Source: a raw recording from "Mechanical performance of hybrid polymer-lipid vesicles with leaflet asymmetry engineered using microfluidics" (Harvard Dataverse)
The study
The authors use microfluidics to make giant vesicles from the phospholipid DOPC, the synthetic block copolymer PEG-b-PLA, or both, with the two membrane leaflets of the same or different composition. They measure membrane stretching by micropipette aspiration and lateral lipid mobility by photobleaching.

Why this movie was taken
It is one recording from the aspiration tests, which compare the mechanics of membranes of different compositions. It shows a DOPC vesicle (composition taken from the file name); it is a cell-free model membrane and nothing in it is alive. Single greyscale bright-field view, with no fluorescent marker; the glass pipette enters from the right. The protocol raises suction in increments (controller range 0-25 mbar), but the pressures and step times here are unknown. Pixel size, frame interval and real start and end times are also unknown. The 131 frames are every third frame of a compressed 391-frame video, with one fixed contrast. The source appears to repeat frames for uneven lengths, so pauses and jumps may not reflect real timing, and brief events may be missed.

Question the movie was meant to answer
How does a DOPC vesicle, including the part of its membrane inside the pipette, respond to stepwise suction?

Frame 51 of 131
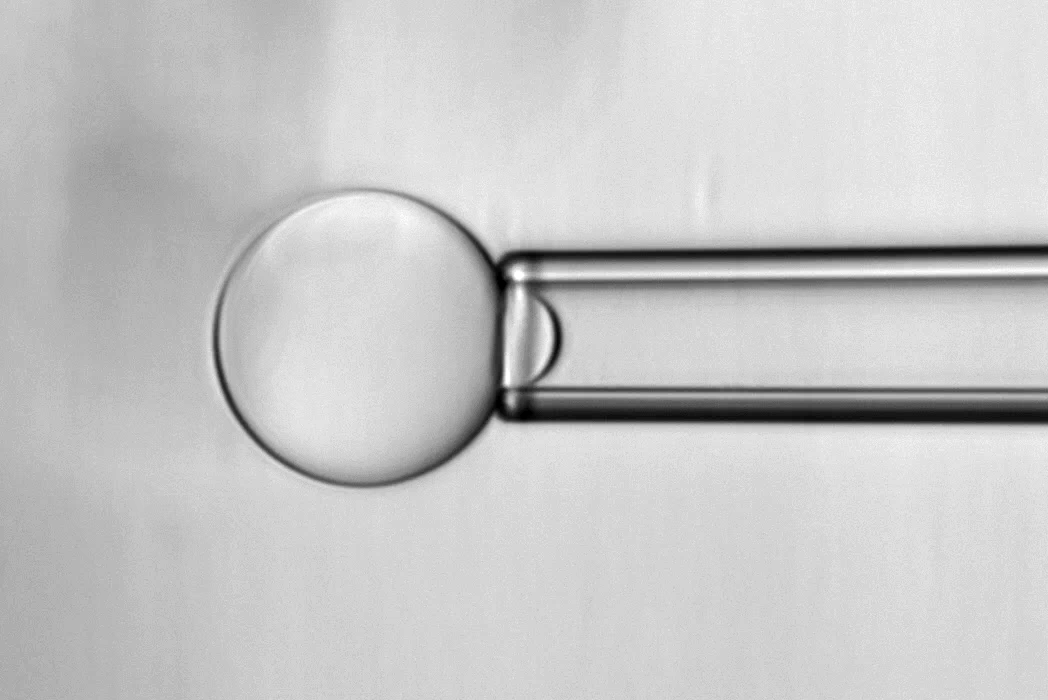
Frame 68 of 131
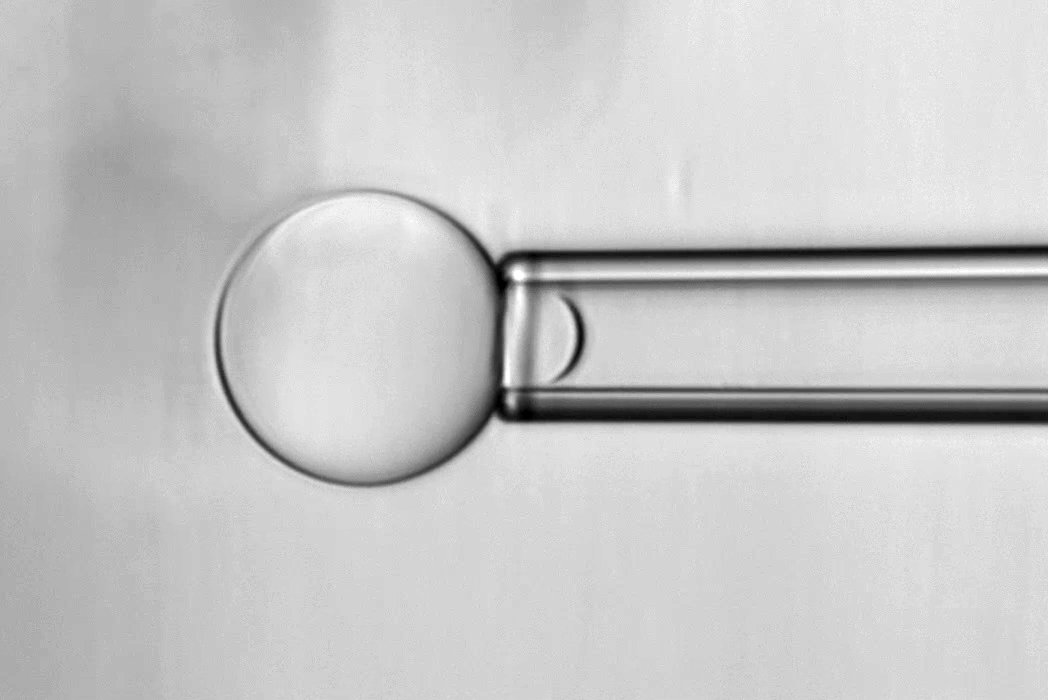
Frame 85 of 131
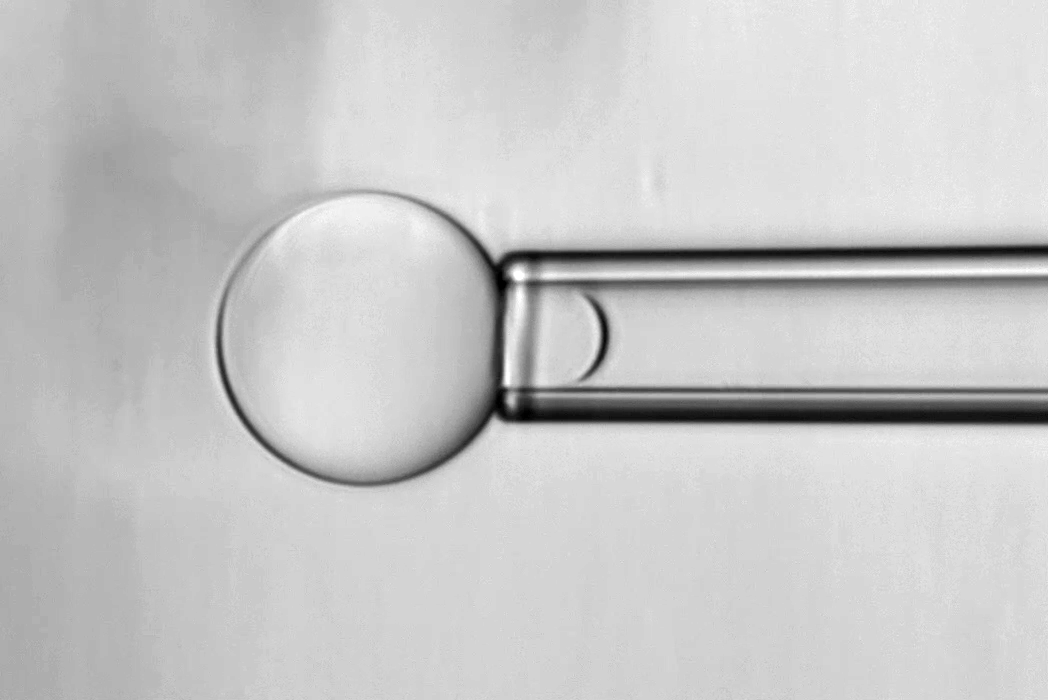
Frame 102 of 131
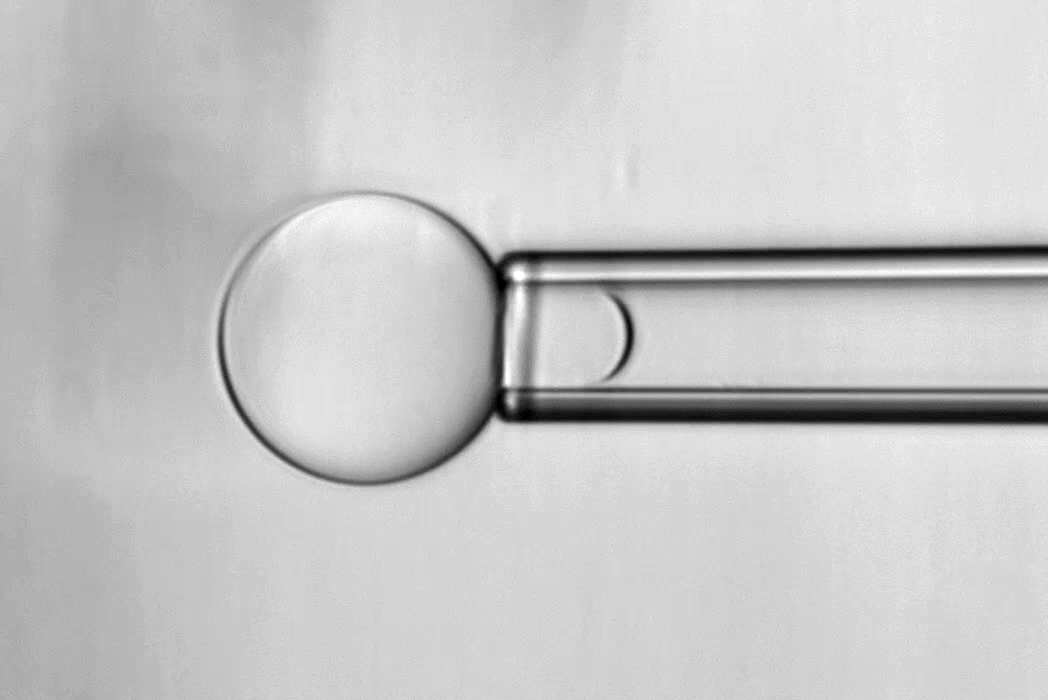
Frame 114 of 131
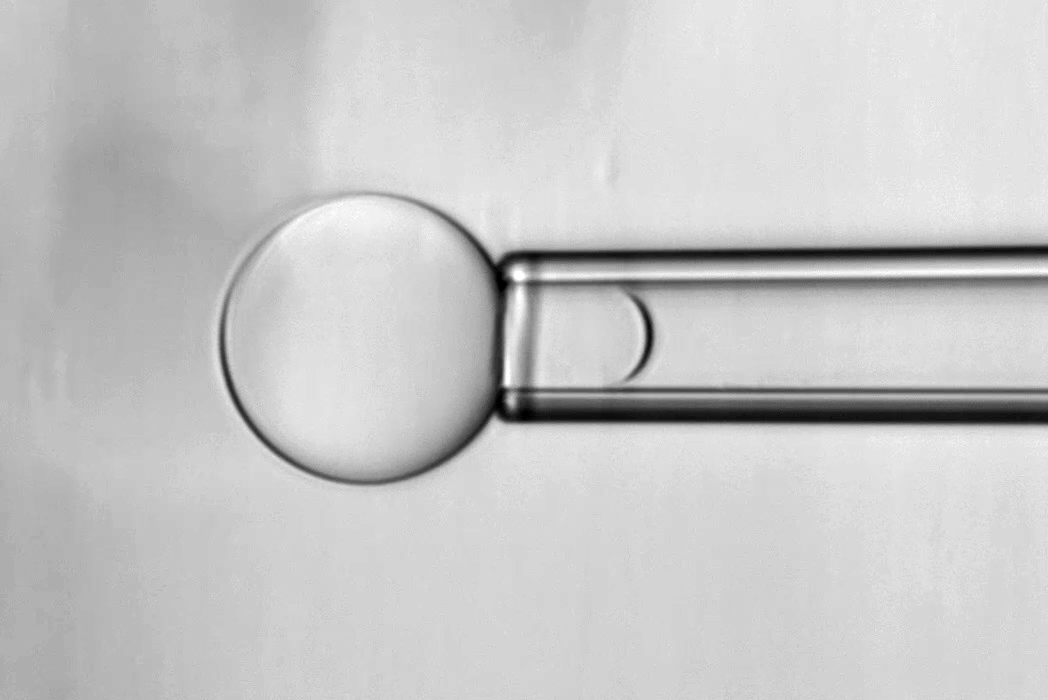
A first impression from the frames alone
Apparent area keeps growing at an even pace past the usual DOPC limit, without the slowing expected as undulations run out. Seen: from about frame 41 the tongue cap advances almost linearly with frame number. It shows no fast soft start and no late slowing, and the tongue is still intact at an apparent gain of about 6-8% (earlier notes, from image proportions). Established: smoothing of undulations yields area roughly as the logarithm of tension, so under a steady pressure rise it should slow down. Direct stretching yields area linearly, but fluid lipid bilayers usually lyse at a few percent. Inference: the linearity looks like stretching while the size looks too large for it. Candidates are an unusually tough or oil-bearing bilayer, a reserve that feeds area slowly, an error in apparent bore radius, or a pressure programme that happens to hide the curvature of the response. One test is available without new imaging. The bore radius is about a third of the body radius, and the controller range stops at 25 mbar, so the maximum possible tension scales only with real bore radius. If that maximum falls below the tension needed for 6-8% true stretch at a normal DOPC modulus, pure stretching is ruled out.

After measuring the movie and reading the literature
DOPC vesicle gains 8% area before bursting
In one recording labelled as DOPC, an artificial membrane bag under suction steadily gained about 8% apparent area (roughly 7-9%) before bursting, more than twice the stretch usually quoted for this lipid; smoothing of thermal ripples is too small to supply it, but unusual stretch and hidden membrane cannot be told apart.

The tests that would decide the cause cannot be run here: there is no pressure log, scale, unloading, prestressing or second DOPC vesicle. What follows rests on 1 of 1 DOPC vesicle and one rupture.

The tongue lengthens as described. Its tip is still until about frame 26, creeps until about frame 42, then moves at 1.36-1.42 px per frame (frames 51-82), rising to 1.66 just before lysis between frames 114 and 115. It never slows, but it is not exactly linear.

The size is real. The cap's curvature gives a bore of 54.3 px; assuming constant volume gives 52.8 px. Using the first, untuned value, volume drifts only 0.3%. Apparent area grows by about 8.3%, or 6.9% from frame 51, with ranges of 6.7-9.4% and 6.1-7.4%. A total near 5% needs a bore of 38-40 px. The body outline stays circular to about 0.4% and the bore widens by only about 0.5 px along the tongue.

Could processing have made this? Repeated, skipped and compressed frames could alter the apparent pace, so evenness in time is weak evidence. They cannot alter the start and end geometry. A single focal plane leaves depth untested, although the volume balance argues against a flattened body.

The reader's linear-versus-logarithmic contrast fails in size: at an assumed bending stiffness of 20 kT, undulations supply about 0.2% per e-fold of tension, too little for slowing to show and far too little to supply 8%.

Measurements against my elastic reading: a linear-elastic model with an assumed ramp (rms 0.081%) barely beats a straight line with an onset (0.096%) and loses to a quadratic (0.065%). Fitted to late frames only, it misses the early creep by up to 0.26% or more of about 1.6%. Emulsion-made POPC showed no effect of oil on modulus (PMC11365108). I therefore give a softened or more extensible membrane about 45% and hidden membrane about 38%. Ordinary DOPC would need about 21 mN/m; the 25 mbar limit excludes that only below a bore radius of about 10.5 um.

The only other movie, of unknown composition with visible buds, also does not slow, but accelerates strongly, with a rough gain of 11-13%. It is not a replicate.

Nearest known result: a compiled DOPC maximum dilation of 3.2% (PMC4548244). Left as new is one vesicle at about 8%. The abstract calls the lipid leaflet stretchable; the unread paper may already plot this strain. Unloading before lysis and pulling again would separate a spent reservoir from a soft membrane.

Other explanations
Reservoir feeding area (submicron buds, tubes, folds, extra lamellae, lipid/oil pocket): about 38%. For: gain exceeds usual DOPC lysis; no prestressing seen; the early creep and late acceleration are not predicted by the simple elastic ramp; the other movie has buds and gains more. Against: no reservoir visible; even uptake. Bright field cannot show submicron tubes.
Full stretch of ordinary DOPC: about 8%. Needs about 21 mN/m at K_A 250, so bore radius at least 10.5 um and body radius at least 29 um at 25 mbar. Without a scale it is not excluded by the pressure ceiling, but is far above common DOPC lysis tension (about 10 mN/m, established knowledge).
Bore-radius, refraction or taper error: under 3%.
Slack from a flattened, settled body: about 3%. Rounding would shrink the outline more than the tongue volume requires; measured shrinkage is slightly less (52.8 vs 54.3 px). Depth was not imaged.
Pure undulation smoothing: under 1%.
Mislabelled or polymer-bearing vesicle: about 3%, untestable here.

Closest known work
Nearest: PMC4548244 (opened): compiled DOPC maximum dilation 0.032, K_A 310 mN/m (POPC 0.063). Same lipid and measure of extensibility; what is left as new is one DOPC-labelled vesicle reaching about 8% apparent gain with no slowing, cause unknown.
PMC11365108 (opened): POPC vesicles, electroformed or inverted emulsion, K_A about 250 mN/m, prestressed against area stored in nanostructures; oil had no detectable effect. Same method; different lipid and preparation, with a pressure record.
PMC8564416 (opened): nanotube reservoirs give large elastic-looking stretch; ordinary lipid membranes rupture at under 2-4%. A reservoir can mimic elasticity; that system is multicomponent.
PMC4813965 (opened): polymer vesicles; cites lipid critical strain of at most 0.05 and the usual strain formula.
PMC9040846 (opened): rupture-tension review; no 8% DOPC case in the passages read.
PMC9814093, PMC6081385: abstracts only.

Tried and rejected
Bore-radius, taper and outline-shape errors: too small.
Late slowing as a discriminator: the expected log term is only 0.28% over frames 51-114, rms 0.081 vs 0.071 (a=0.2%, ramp start frame 30); its absence is uninformative.
My claim that cap geometry explains the slow start: narrowed after the held-out test.
Suction steps: none resolved.
First tracker on the second movie lost the cap; replaced by a path search checked on the kymograph.
25 mbar ceiling: undecidable without scale.

